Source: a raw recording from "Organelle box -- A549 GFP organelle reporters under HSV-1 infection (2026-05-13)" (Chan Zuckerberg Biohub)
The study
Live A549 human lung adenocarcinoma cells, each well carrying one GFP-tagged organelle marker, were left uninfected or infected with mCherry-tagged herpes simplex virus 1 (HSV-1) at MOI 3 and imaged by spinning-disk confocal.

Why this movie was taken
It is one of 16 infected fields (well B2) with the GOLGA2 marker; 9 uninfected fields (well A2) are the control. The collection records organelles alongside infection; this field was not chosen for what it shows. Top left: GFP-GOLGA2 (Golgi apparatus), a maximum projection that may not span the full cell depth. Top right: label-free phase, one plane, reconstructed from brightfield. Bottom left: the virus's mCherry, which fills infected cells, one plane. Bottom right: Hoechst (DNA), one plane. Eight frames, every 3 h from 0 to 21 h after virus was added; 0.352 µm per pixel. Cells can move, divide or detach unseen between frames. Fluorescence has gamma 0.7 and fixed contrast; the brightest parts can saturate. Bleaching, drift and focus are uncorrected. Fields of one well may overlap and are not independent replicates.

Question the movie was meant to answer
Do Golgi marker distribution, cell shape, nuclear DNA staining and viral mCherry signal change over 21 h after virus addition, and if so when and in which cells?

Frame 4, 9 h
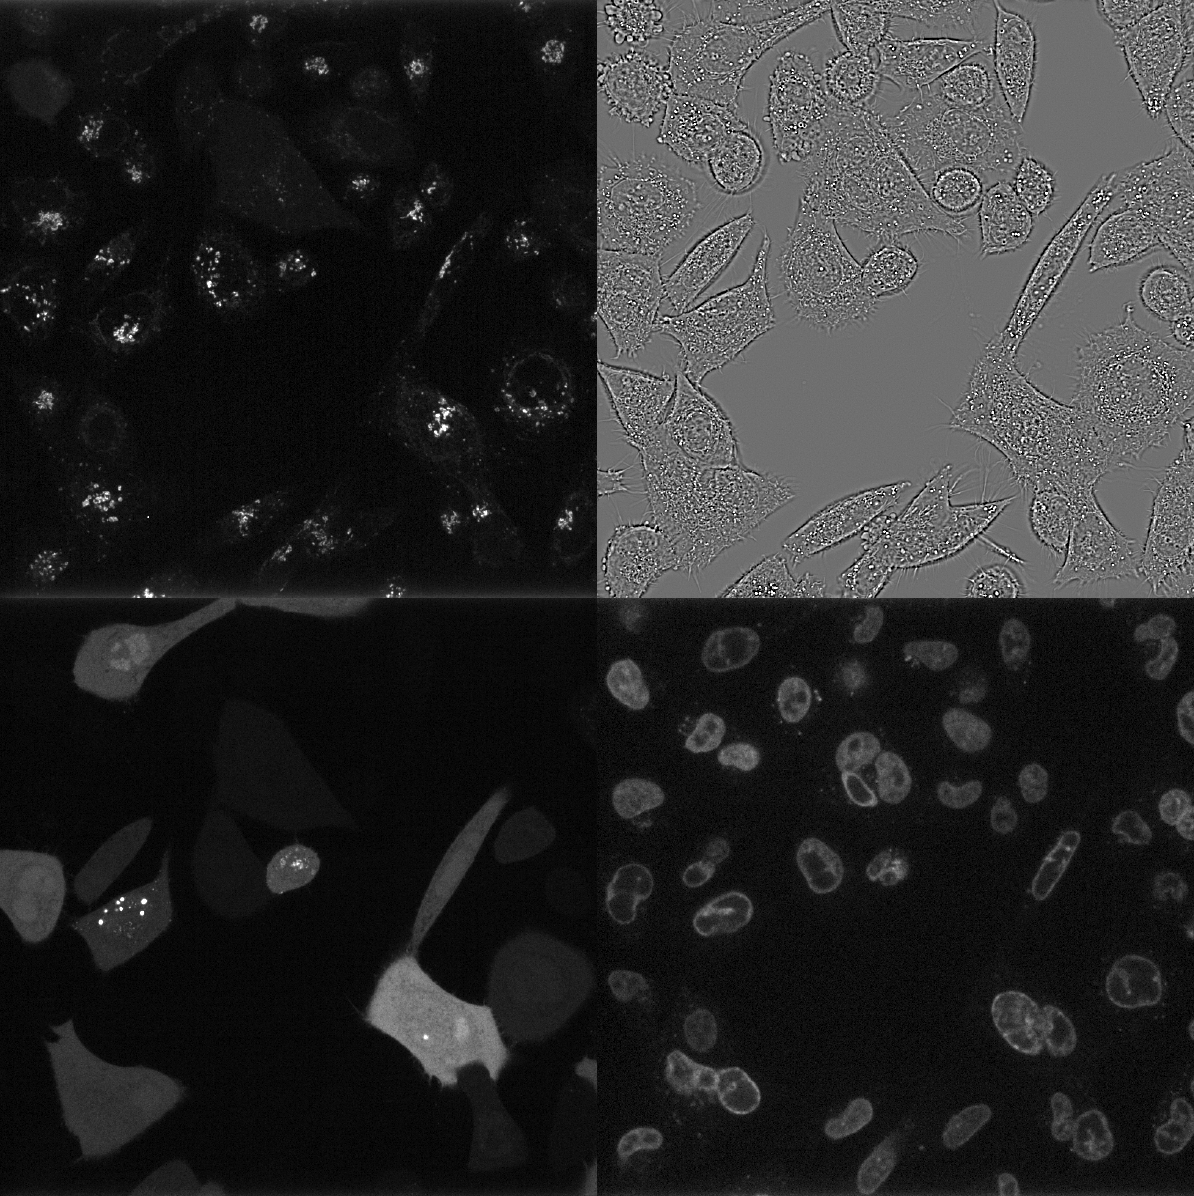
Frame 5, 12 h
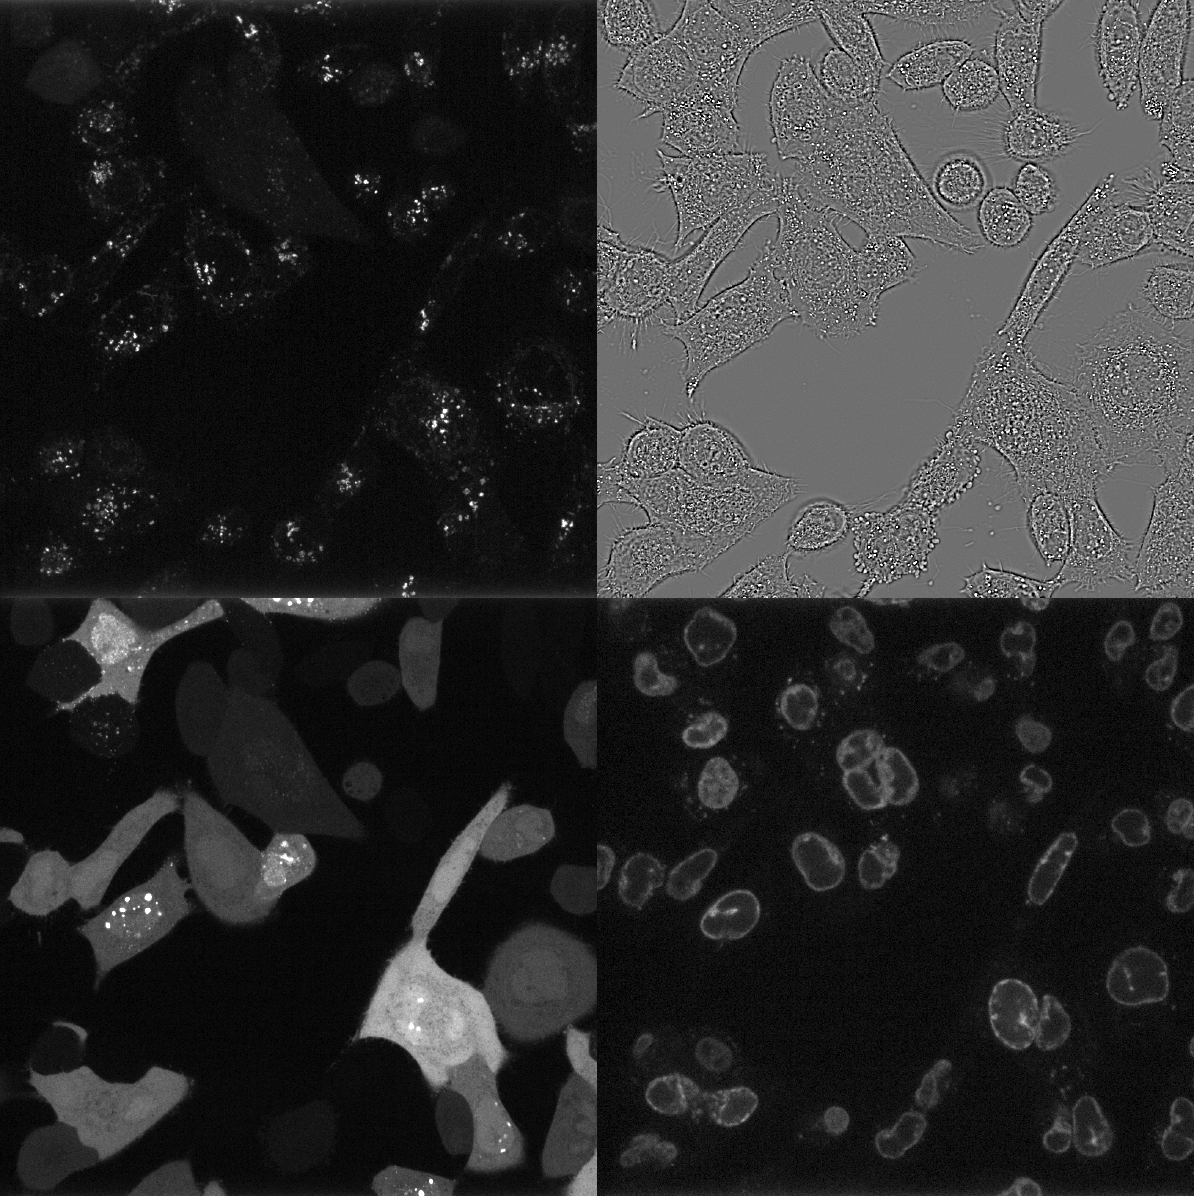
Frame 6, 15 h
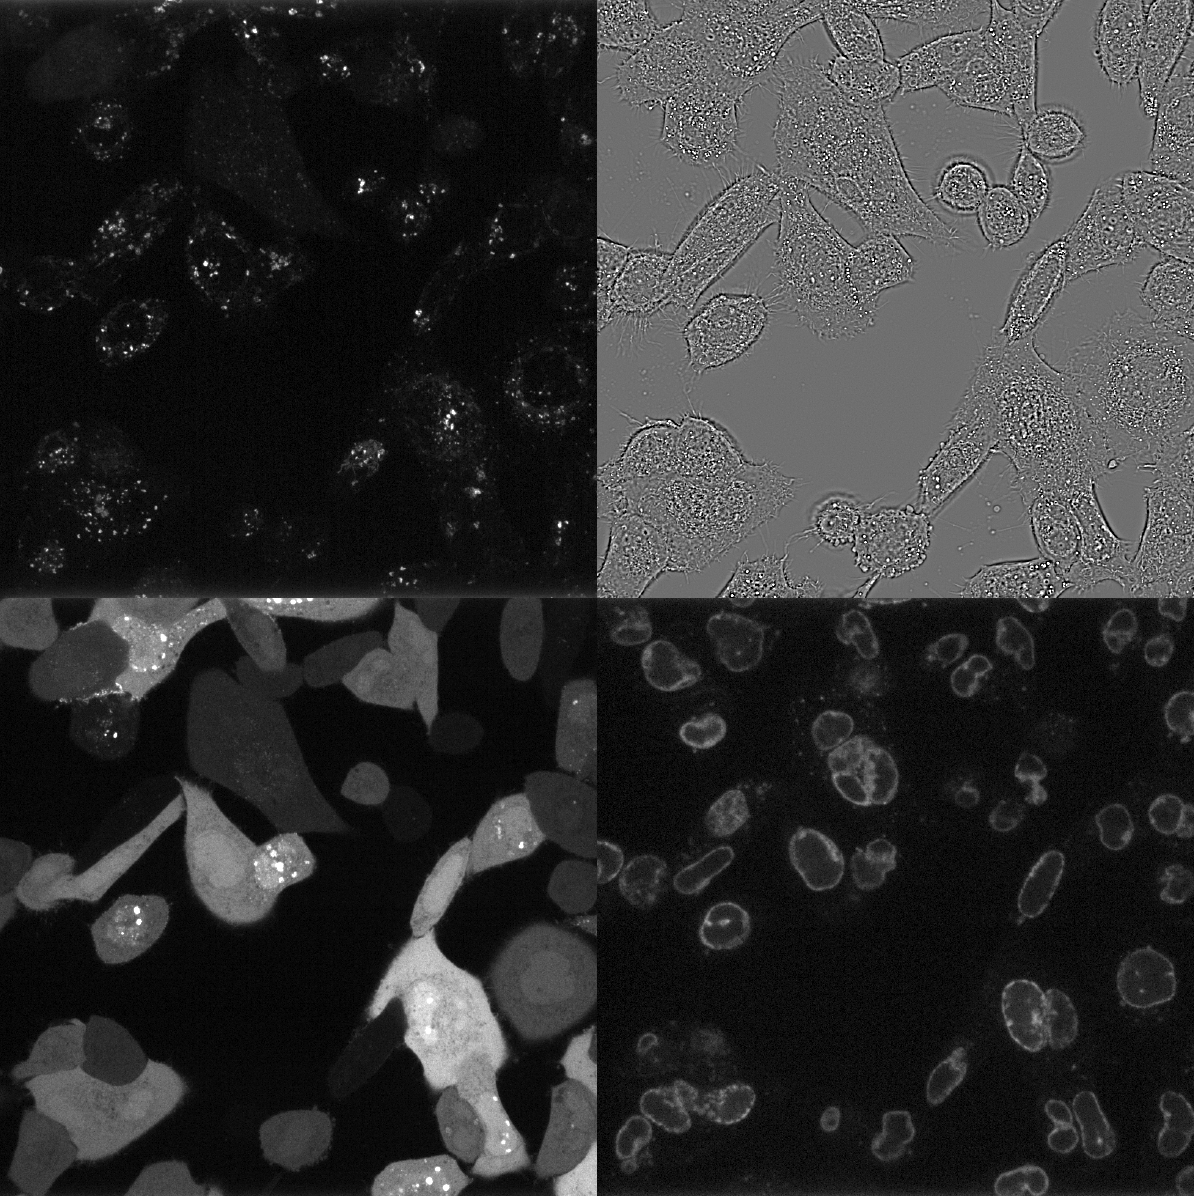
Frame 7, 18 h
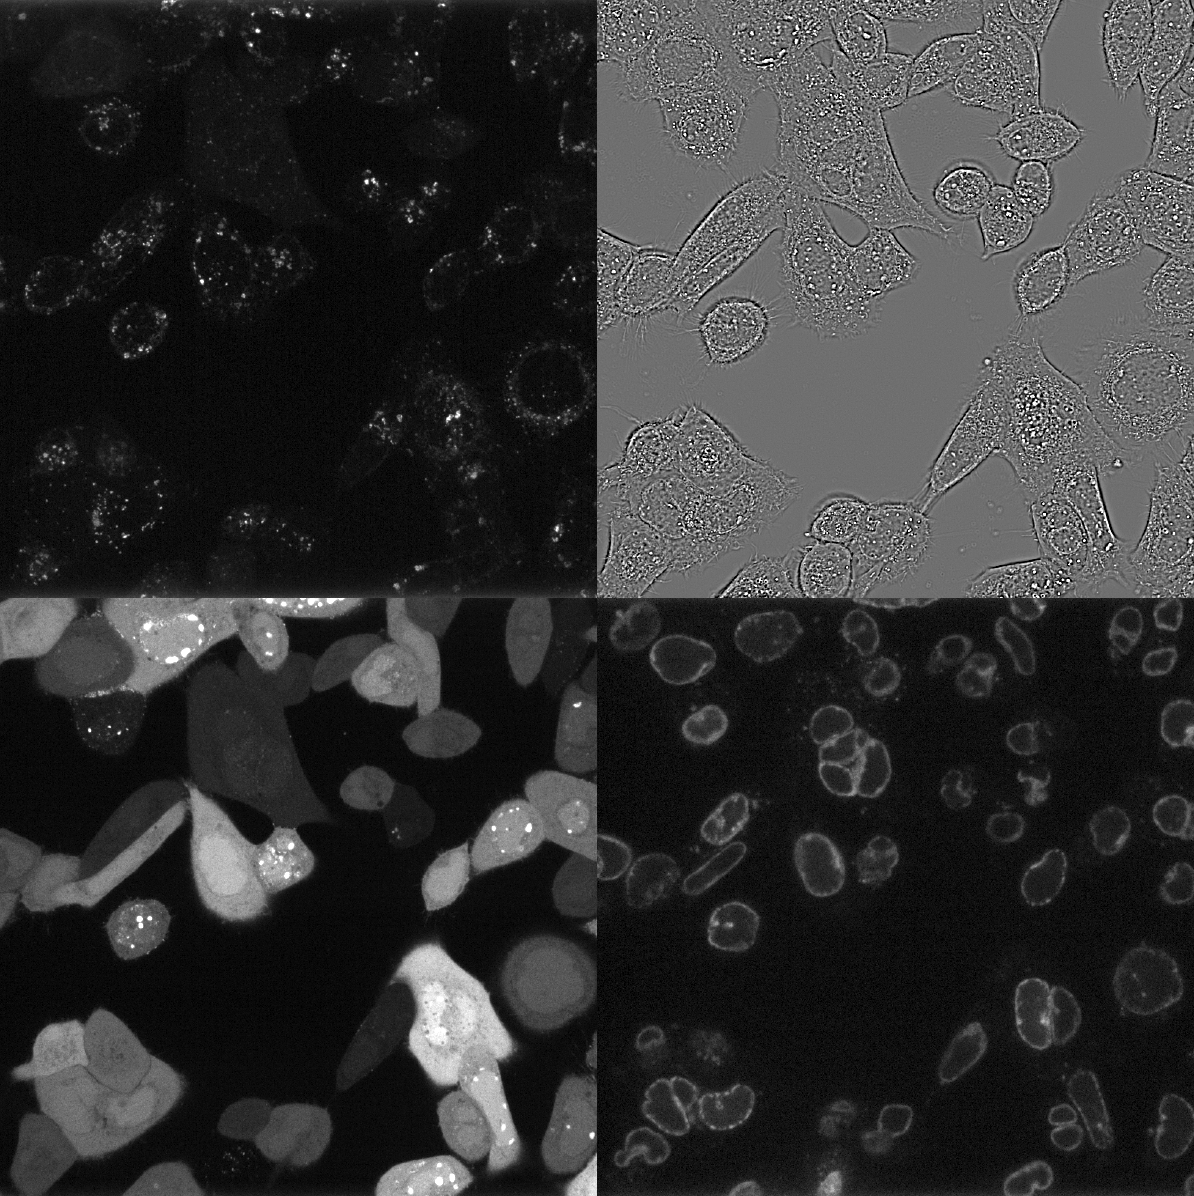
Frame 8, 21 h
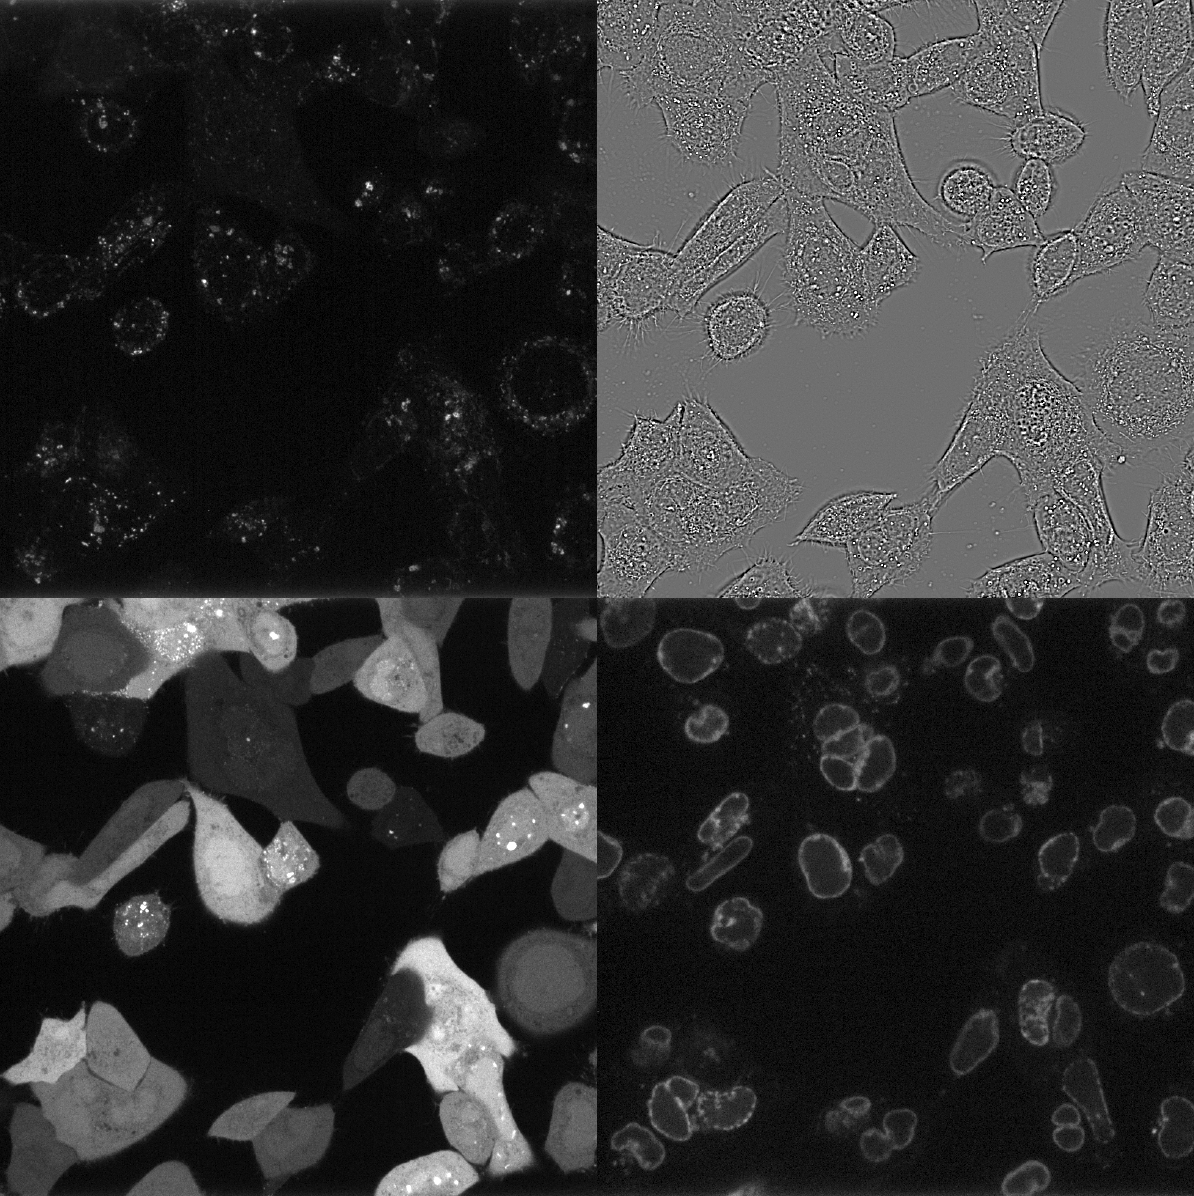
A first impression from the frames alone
Nuclei gather into one cluster in a growing infected syncytium while its Golgi marker stays diffuse. Seen: the cell goes from two nuclei to three by 9 h and four by 15 h. The last nucleus moves beside the others within one 3 h interval of its cell boundary disappearing. All four stay crowded with chromatin rims to 21 h, while mCherry stays even and weak. GOLGA2 was faint and diffuse in this cell from 0 h, so it has no obvious compact Golgi to organise around. Known: in other syncytia, nuclei are gathered by microtubule motors, and HSV-1 can disrupt microtubules. Inference: either directed nuclear transport survives in a cell with advanced nuclear remodelling, or contraction of the merged cell packs the nuclei passively. Sharing cytoplasm may also bring replication proteins to nuclei that received no genome of their own.

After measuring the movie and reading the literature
Nuclei often crowd together when HSV-1-infected cells fuse
When herpes-infected lung cells merged, their nuclei usually, but not always, ended up pressed together (a lasting compact group in 4 of 7 merged cells picked by eye), and in one cell an incoming nucleus shifted about 12-16 µm in the 3 hours in which its cell boundary vanished.

What cannot be tested comes first: there is no microtubule label, no inhibitor, no 3D Hoechst and only one frame every 3 h, so the force that gathers the nuclei is unknown.

What is seen is a flat A549 cell with two adjacent nuclei from 0 h. Between 6 and 9 h it takes in a small round neighbour that was already weakly mCherry-positive with rimmed chromatin. Between 12 and 15 h it takes in a fourth cell: at 12 h that cell is dimmer (39 against 48-50) behind a boundary, at 15 h equal (63 against 62) with none. Equalisation supports true fusion. In B2_1 a cell lying over a syncytium keeps a sharp mCherry outline for 9 h, so stacking would probably have shown.

The fourth nucleus moved about 2 µm in each of two earlier intervals, then 12-16 µm, depending on method, in the fusion interval, and stayed about 10 µm from its neighbour. The field median is 4.3 µm and the next credible step 10.6 µm. The near edge moved only about 4 µm and area fell about 7%. Against uniqueness, about 2% of matched steps in uninfected fields are as large, so the evidence is the timing in one nucleus.

The first report needs narrowing. The first two nuclei never had to gather and the third was already beside them, so 1 of 2 incoming nuclei made a long move. The third cell had a compact Golgi until 6 h. Both incoming nuclei were remodelled before fusion, which removes them as examples of conversion by shared viral proteins.

Across 7 syncytia picked by eye in 4 fields of one well, 4 formed lasting compact groups, 1 formed a touching chain that later loosened, and 2 kept a nucleus or group apart. In B2_6 the third nucleus itself moved only 5.6 µm at fusion. Two uninfected fields showed no DNA blob of that size, although B2_1 had 1-2 before 9 h. Gathering is therefore common in this sample but not universal, and passive reshaping remains a serious rival (35%).

Projection affects only the GFP panel, and no averaging was applied; single Hoechst planes may hide height differences but would not by themselves make a tracked nucleus shift sideways by over 10 µm. Gamma and saturation do not affect the positions.

HSV-1 syncytia are known and nuclear clustering and scattering have been filmed in HIV syncytia. What remains new is one HSV-1/A549 example in which the step and the boundary loss share a 3 h interval. This is an ordinary, well-documented case rather than a new mechanism.

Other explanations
1. Passive packing by reshaping or contraction. For: edge in by about 4 µm, area -7%; B2_6 A's third nucleus hardly moved itself. Against: the fourth nucleus moved about 7-8 µm farther than the edge in x. About 35%.
2. Cells stacked in height. Against: mCherry even and boundary-free 15-21 h, nuclei abut in one Hoechst plane. B2_1 shows what stacking looks like: a cell overlapping a bright syncytium keeps a sharp mCherry outline from 12 to 21 h. Not excluded without 3D. About 4%.
3. Division without cytokinesis. Against: incoming nuclei are traced from neighbouring cells. Under 2%. Origin of the first pair before 0 h is unknown.
4. Identity swap of the round third cell with the round cell at (355,195). Against: that cell reads 9.5 at 9 h against 10.3 for the donor at 6 h while infected cells brightened, and a rimmed nucleus stays in place. About 5%.
5. Genome-free nuclei converted by shared proteins: both donor nuclei had rims before fusion, so only the two host nuclei could qualify; at MOI 3 direct infection is simpler. Not testable here.

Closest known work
Nearest opened: PMC4690882 (passages): HIV-1 T-cell syncytia imaged live, nuclei tightly clustered or scattered and switching between the two. Same: clustering, and its incompleteness, in virus-made syncytia. Differs: HIV, migrating T cells, no step timed to a fusion event in the passages read. Left as new: only the HSV-1/A549 case with a nuclear step in the same 3 h interval as boundary loss.
PMC4488439 (passages): HSV-1 R7020 syncytia in smooth muscle cells at 24 h, membranes contracting toward nuclei; no nuclear tracking in passages read.
PMC8537622 (passages): review; HSV syncytia often have no more than 10 nuclei; nothing on nuclear transport in passages found.
PMC10535440 (passages): UL24 mutants give syncytial plaques; plaque phenotype only.
PMC8472861 (passages): henipavirus syncytia, size and occurrence.
Older work on microtubules moving nuclei in virus-induced syncytia is recalled from memory only; searched by topic, not found or opened. It probably makes the behaviour known in kind.

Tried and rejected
Automatic segmentation merges touching rimmed nuclei from 9 h and yields border artefacts and mismatches, so key centres were read by eye; I no longer use its 14.5 µm maximum. Phase registration failed at 0-9 h, so DNA-panel registration was used. Threshold mask of the syncytium swallowed neighbours; hand polygons used instead. Golgi loss caused by fusion: not shown, since the donor signal was already falling and another cell's thresholded Golgi fell from 116.7k to 52.1k over 6-9 h. PMC2107547, a guess for an older paper, was unavailable.

